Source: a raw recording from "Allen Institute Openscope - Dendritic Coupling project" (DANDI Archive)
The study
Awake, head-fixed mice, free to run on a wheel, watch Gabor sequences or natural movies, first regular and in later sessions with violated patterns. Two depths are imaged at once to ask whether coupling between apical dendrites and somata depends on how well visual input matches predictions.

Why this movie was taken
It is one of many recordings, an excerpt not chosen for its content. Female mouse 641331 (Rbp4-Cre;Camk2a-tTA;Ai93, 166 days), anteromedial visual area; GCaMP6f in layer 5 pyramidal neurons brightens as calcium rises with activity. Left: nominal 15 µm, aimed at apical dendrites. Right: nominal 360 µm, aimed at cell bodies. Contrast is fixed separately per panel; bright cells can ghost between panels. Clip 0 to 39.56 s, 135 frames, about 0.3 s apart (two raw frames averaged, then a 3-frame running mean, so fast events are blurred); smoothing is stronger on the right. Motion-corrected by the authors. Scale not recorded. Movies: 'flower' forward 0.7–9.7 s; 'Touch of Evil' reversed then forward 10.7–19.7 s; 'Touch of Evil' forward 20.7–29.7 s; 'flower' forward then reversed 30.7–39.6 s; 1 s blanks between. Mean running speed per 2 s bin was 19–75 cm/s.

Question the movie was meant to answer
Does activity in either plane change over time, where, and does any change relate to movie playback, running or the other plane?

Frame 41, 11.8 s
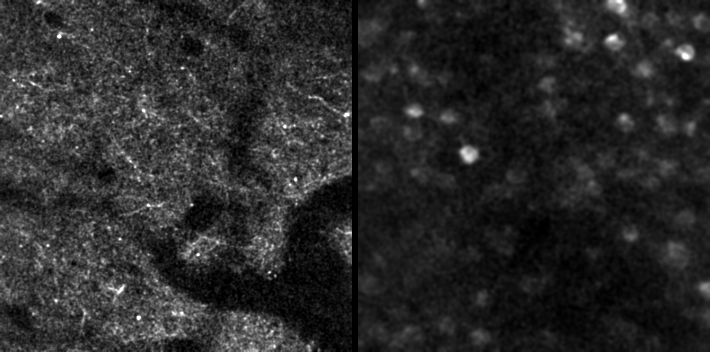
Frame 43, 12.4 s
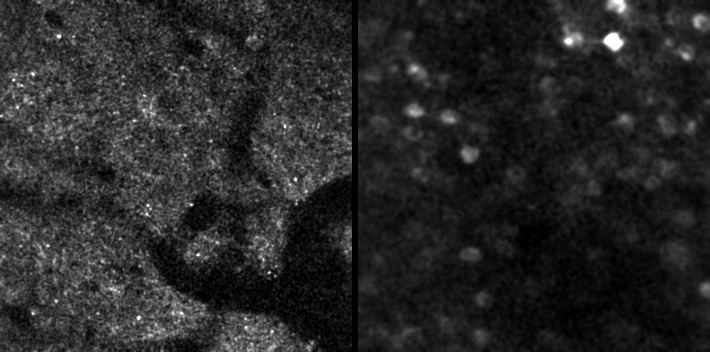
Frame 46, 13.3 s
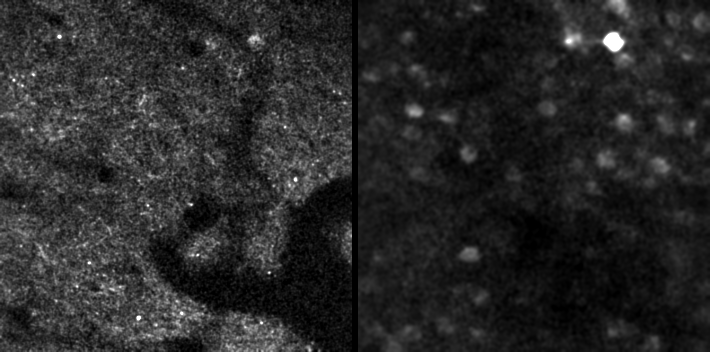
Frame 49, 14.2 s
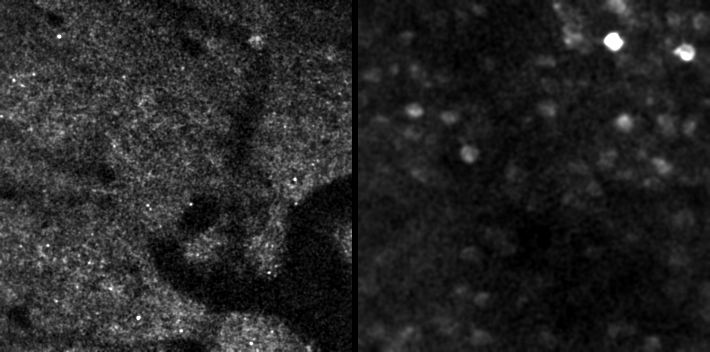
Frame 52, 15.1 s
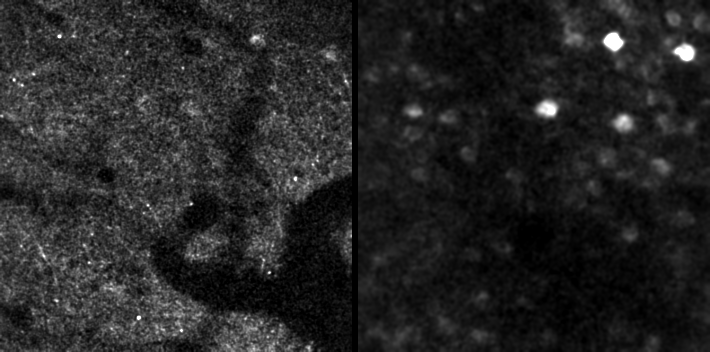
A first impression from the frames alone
Somatic bursts in the reversed 'Touch of Evil' recur in reversed order during the forward showing, as if the second half were played backwards. Frames: the ring-like soma peaks near 11.8 s and stays visible to about 14.5 s, the lower soma is clear at 12.4-13.3 s, and the lower-pair soma is active at about 13.0-14.5 s. In the forward showing the order is inverted: the lower-pair soma at 26.3-26.9 s, the lower soma at 26.9-28.0 s, and the ring-like soma last, with a late peak near 28.6 s. Each early and late time sums to roughly 40-41 s. That is what image n played backward from the clip's end (start 10.7 s) and forward (start 20.7 s) would give. Together with the known 5.9 s match, it suggests the mixed clip was the movie's second half backward, then its first half forward. Inference: these cells follow image content largely regardless of playback direction. The notes found only same-direction repeats. The set of cells is small and was chosen after viewing, so coincidence remains possible.

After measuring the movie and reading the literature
A few cells may follow reversed film content
In one mouse, 7 of the 23 visual-cortex cells that fired while a film clip was (probably) run backward fired again at roughly mirror-image times when it ran forward, but two or three co-firing groups carry the pattern, each film version was seen once, and chance is not excluded.

The decisive tests could not be run: no stimulus frame table, repeat trials or eye position were available. What follows is one showing of each film version in one mouse.

The mouse saw 'Touch of Evil' in a mixed version (reversed, then forward), then forward. The first reader saw three AM layer 5 cell bodies fire early in the mixed clip and again, in inverted order, late in the forward one. The bursts are real, 3 of 3 [4, 12, 17]. The inversion is untidy: the ring and lower somata each burst twice late, and peak order over nine cells is not significantly inverted (rho = -0.16) [27].

Over 50 unselected spots, activity in the first part of the mixed clip resembles the forward clip most along times summing to 41.0 s, the best of all sums tested [27]; a palindrome sum gives almost nothing [31]. The value suits a film run backward from its end with a delay of about 0.3 s, and agrees with the solid 5.9 s same-direction match in the second part [8, 14]. Together they suggest that the last 4.1 s ran backward, then the first 4.9 s forward. This is inference.

The count is modest: 7 of 23 early-firing cells have a mirror-compatible late partner; 16 do not, including the strongest. A same-direction lag also yields seven [22]. Shuffles that keep co-firing give p about 0.07, and 0.11-0.21 without the picked cells [17, 31]. Two or three co-firing groups carry everything; removing eight cells abolishes the match [27]. A mirror at 41.0 s also appears where the film should run forward [14], and the flower clips do not fit the same layout neatly [17, 18]. The dendritic plane's first half shows no mirror [18], though it ghosts with the somata [31].

Image processing is unlikely to be the cause: data thinned to non-overlapping averages give the same sum, and running does not track these cells [31]. The short excerpt is the real weakness.

None of three other movies clearly repeats it. In the second mouse with full reversal, the flower same-direction control failed, so it is uninformative [18]. The forward-only movie from the same mouse shows a repeat and no mirror [18].

The nearest opened paper found that many mouse visual-area responses, AM-PM included, to scrambled film frames can be rearranged by frame to resemble the continuous response [25, 30]. Content-following under broken order is thus known; only reversed playback in AM layer 5 would be new, and it is not established here.

I put content-driven recurrence in a few groups at about 50%, coincidence at 38%. The claim that cells follow content largely regardless of direction is not supported for this population. Averaging all trials with the frame table would settle it.

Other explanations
1. Coincidence plus post-hoc cell choice, helped by multi-peaked traces and co-firing: about 38%. For: marginal shuffles, equal count (7) for a same-direction lag [22], higher same-direction score without picked cells [14]. Against: peak sits where the 5.9 s lag predicts, best of all sums [27].
2. Co-firing groups recur with internal state, running or eye movement: about 11%. Against: per-cell correlation with running, all eight carrying cells, -0.14 to +0.05; population -0.18 [31]. Not excluded: arousal and gaze, not available here. Windows from different films never score as high (0 of 438) [17], but different films are anticorrelated overall, so this is weak.
3. Low-level features (luminance, contrast) recurring in the film rather than the same frames: a variant of content driving, not separable without the stimulus.
4. Artefact: about 1%. No duplicated frames [1]; bursts are local, soma-sized and unclipped in the named cells [12]. Same-spot left-panel signal follows the ring (r = 0.77) and lower soma (0.71) [31], as expected from plane ghosting; this cannot create mirrored timing, but makes the left panel no independent check at those spots.
Processing: two-frame averaging and the 3-frame running mean blur times by up to about 1 s but are short against the 11-17 s intervals; every-third-frame data give the same sum [31]. The excerpt matters most: one showing of each version in a 40 s clip lets chance patterns look real.

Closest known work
Nearest, opened (passages) [25, 30]: PMC10619982, mouse Neuropixels, LGN, V1, AM-PM and hippocampus. Frames shown in order and in a fixed scrambled order; a substantial fraction of visual-area responses, rearranged by frame, resembled continuous-film responses; AM-PM delay 91 ms. Same: frame content drives cells, AM-PM included, when order is broken. Differs: scrambled not reversed, spikes not layer 5 calcium, many trials. Left as new: only reversed playback in AM layer 5, and that is not established here.
PMC8397750 (opened, no reverse-playback match [26]; abstract [6]): time-locked episodic responses to repeated film clips in mouse V1.
PMC11933010 (opened [19]): superior colliculus film responses; names reversed playback as a manipulation still needed.
PMC8295255 (abstract only [28]): persistence of movie coding in rat visual hierarchy.
PMC8514453 (abstract only [29]): macaque V1 trajectories for natural image sequences.

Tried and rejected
- Three-cell inverted order as proof: rejected; double late peaks, rank order not significant [17, 27].
- Independent per-cell shifts as main test: too lenient; replaced by group-keeping shifts (p = 0.067; 0.11 without picked cells) [31].
- Dendritic plane: first half no mirror (-0.05), while the second half recovers lag 6.2 s (0.143); but there a 43.4 s mirror also reaches 0.091, and for flower a mirror at 41.0 s (0.073) beats the 30.4 s lag (0.040) [18]. That flower mirror does not fit my layout (expected near 45-46 s); the panel also ghosts.
- Flower mixed clip as internal replicate: somata repeat at 30.1 s lag up to 36-37 s, i.e. about 6 s in, later than a switch near 4.9 s predicts unless calcium delay is allowed; a mirror at 42.8 s (0.258) also does not fit [17, 18]. Counts against a shared layout.
- Other mice: best sums elsewhere, failed control, or slow blocks [13, 18]. In rec_15985024 the flower reversed part matches at lag 5.7-6.0 s (0.41), but a mirror at 20.5 s is higher (0.49) [18].
- Running: no relation [31].

